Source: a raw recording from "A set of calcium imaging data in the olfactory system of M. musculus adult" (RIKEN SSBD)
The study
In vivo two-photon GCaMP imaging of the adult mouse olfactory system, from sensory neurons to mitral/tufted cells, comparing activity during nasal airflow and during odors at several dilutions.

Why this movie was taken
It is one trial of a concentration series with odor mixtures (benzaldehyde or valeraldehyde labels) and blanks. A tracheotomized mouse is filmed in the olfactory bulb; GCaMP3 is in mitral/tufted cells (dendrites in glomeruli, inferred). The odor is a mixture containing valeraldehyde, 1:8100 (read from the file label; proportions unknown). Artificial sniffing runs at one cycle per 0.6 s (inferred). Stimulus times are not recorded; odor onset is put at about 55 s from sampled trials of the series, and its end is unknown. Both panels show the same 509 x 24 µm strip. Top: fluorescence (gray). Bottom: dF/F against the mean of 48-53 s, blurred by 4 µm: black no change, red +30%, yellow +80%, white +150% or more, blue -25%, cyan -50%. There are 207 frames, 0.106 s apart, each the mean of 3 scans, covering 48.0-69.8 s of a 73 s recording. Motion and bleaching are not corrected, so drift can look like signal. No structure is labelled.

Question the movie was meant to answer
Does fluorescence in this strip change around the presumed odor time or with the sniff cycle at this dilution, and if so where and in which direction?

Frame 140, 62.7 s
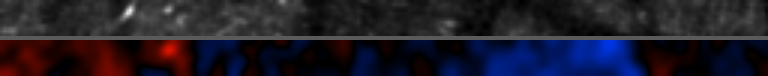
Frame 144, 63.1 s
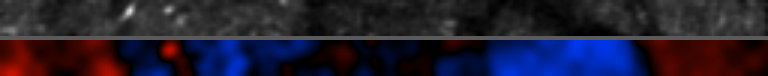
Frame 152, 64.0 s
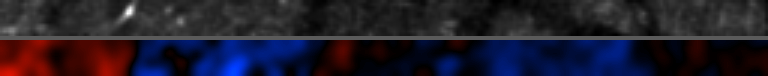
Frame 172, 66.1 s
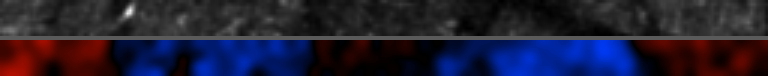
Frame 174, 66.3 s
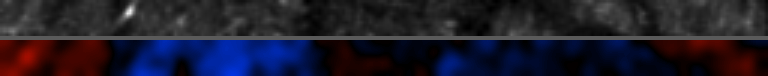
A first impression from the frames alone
Excited glomerulus undershoots and loses its airflow rhythm for at least six seconds. Frames: after the odor response clears, these tufts settle about 10-14% below baseline with only about 1% sniff ripple, against about 4-5% either side of baseline before odor. Other territories cycle with the sniff at the same moments, so airflow has not stopped. The notes report a smaller fall and a preserved rhythm in a blank. Inference: fatigue of the same sensory axons, residual inhibition, or a calcium-dependent conductance in the tufts. Losing both mean and rhythm points to a loss of airflow-driven input and not just a shifted baseline. If so, the odor temporarily makes this glomerulus blind to airflow.

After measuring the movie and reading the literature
One strongly excited glomerulus briefly loses its airflow rhythm
After an odor strongly excited one smell-processing unit in a mouse's olfactory bulb, that unit dimmed below its starting level and lost most of its pulsing with each puff of nasal air until filming ended, in 4 of 4 odor trials but not in the single no-odor trial.

The cause cannot be tested here: no sensory-terminal recording and no airflow pause exist for this strip. What can be counted is one glomerulus in one mouse.

Before odor, the large glomerulus at x 145-295 pulses with each 0.6 s artificial sniff. The mixture triples its displayed fluorescence. Afterwards it falls below its pre-odor troughs and loses about four fifths of its rhythm: mean -23%, amplitude 3.72 to 0.79 units in the offset-subtracted gray panel, or about -11% and 4.5% to 1.0% in the color panel. The first reader's observation is right. The loss is not total; a small ripple with a different phase remains and grows.

It happens in 4 of 4 odor trials, which keep 13-29% of the rhythm, and not in 1 of 1 blank, which keeps 97%; sliding windows before and after never overlap in the odor trials. The blank has a much brighter baseline, so it is an imperfect control.

Could processing make this? Averaging three scans (0.106 s) and smoothing treat all times and places alike and leave over five frames per sniff. The dF/F scaling and gray offset change percentages but not amplitude ratios. The excerpt stops at 69.8 s, so recovery is unseen. Period or waveform change is ruled out. Motion is negligible in the main movie but 0.75 px in Bz300, and A's texture changes (correlation 0.82).

Airflow continues: in the main movie the adjoining bright process keeps 97% of its rhythm, C 84%, and B 75%, though B is suppressed. At matched mean, B keeps far more than A, which argues against pure indicator nonlinearity; only one trial gives that match, and in Bz300 B also loses two thirds.

The reader's broad interpretation needs limiting. Among other territory-trials excited over 1.3-fold, 0 of 12 lost more than half their rhythm; one raised 3.5-fold pulsed more afterwards. Only A and a small structure at x 440-455, possibly part of the same cells, do this. So excitation alone is not enough, and 'blind to airflow' is too strong.

Sensory adaptation is my first choice, at about even odds: habituation of such glomeruli was assigned to the periphery, and mitral/tufted suppression usually follows reduced glutamate. Lingering inhibition is a live rival.

The nearest opened paper, PMC4585128, measures later odor responses. What is left as new is the local loss of odor-free airflow rhythm. The likely source, Iwata et al. 2017, and an odor-afterimage paper could not be read, so priority is unsettled. Terminal imaging with an airflow pause after odor would decide the mechanism.

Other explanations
1. Lingering bulbar inhibition or mitral/tufted after-hyperpolarization (about 30%). For: mean and rhythm fall together; B falls to 10.7% rhythm while suppressed in Val8100, and in Bz300 B ends at mean 0.50 with rhythm ratio 0.32, so suppression can reduce rhythm. Against: at matched mean in Val8100, A 0.77 keeps 0.21 and B 0.80 keeps 0.75. Untested without presynaptic imaging.
2. Indicator nonlinearity at low calcium (about 8%). Against: the same matched comparison, robust to added offsets of 0, 20, 40 units (A 0.27-0.24, B 0.94-0.82). It is matched in only 1 trial; in Bz300 the gap narrows (A mean 0.55, ratio 0.13; B mean 0.50, ratio 0.32). B's basal calcium is unknown.
3. Residual odor in the air line producing the pre-odor 'airflow' rhythm, then adapted away (about 7%). Not tested. A's phase shifts about 100 deg from baseline to odor, weak evidence against.
4. Bleaching, blood absorption, altered airflow (about 3%). Against: neighbors keep or gain rhythm; blank keeps 0.97.
5. Motion or focus (about 2%). Main movie <=0.05 px. Against me: A's texture changes (0.82), and Bz300 and Bz900 shift 0.75 and 0.35 px overall with image correlation 0.67-0.69. Loss map follows rhythm map in Bz300 and Bz900 (r 0.88, 0.84) but no better than it follows brightness (0.92, 0.94); Val trials 0.48, 0.47, so this map test is inconclusive.

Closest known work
Nearest opened: PMC4585128 (passages): GCaMP2 glomeruli after 30 s odor; later odor responses 70% at 1 min, recovered by 6 min, attributed to peripheral adaptation. Same: post-odor loss in M/T glomeruli. Left as new: after several seconds of odor, the odor-free airflow rhythm and mean fall in one glomerulus while neighbors keep theirs.
PMC8059884 (opened): MT suppression tracks reduced glutamate; OSN adaptation proposed. Passages read do not treat post-odor airflow rhythm.
PMC7198493 (opened): odor or mechanical stimulation silences OMP-knockout sensory neurons for seconds; wild-type recovers quickly. Mutant, periphery only.
PMC13116878 (opened): basal glomerular activity partly driven by airflow; supports a tonic airflow contribution.
PMC7378796 (opened): sniff-locking of OSN and M/T cells; no post-odor loss in the passages read.
PMC3610170 and PMC4672005 (opened): no matching passage found.
PMC3761593 (odor afterimage) and PMC4299258 (odorant receptors underlie mechanosensitivity): tried, not open. The afterimage paper could contain a close precedent.

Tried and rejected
Off-frequency fits as noise floor; second harmonic and free period for waveform or frequency change; sliding windows for overlap; registration and texture for motion; blank for drift; color decode for display scaling; matched-mean A/B and added offsets for indicator nonlinearity (passes, but only 1 trial matches); loss-vs-rhythm maps (inconclusive). Rejected: the general rule that odor-excited territories lose their rhythm (0 of 12 others). Not claimed: recovery time, dose dependence, complete loss. Excluded from that count: the spot in Val2700 (pre-odor rhythm only 1.7 times floor, ratio 4.00).

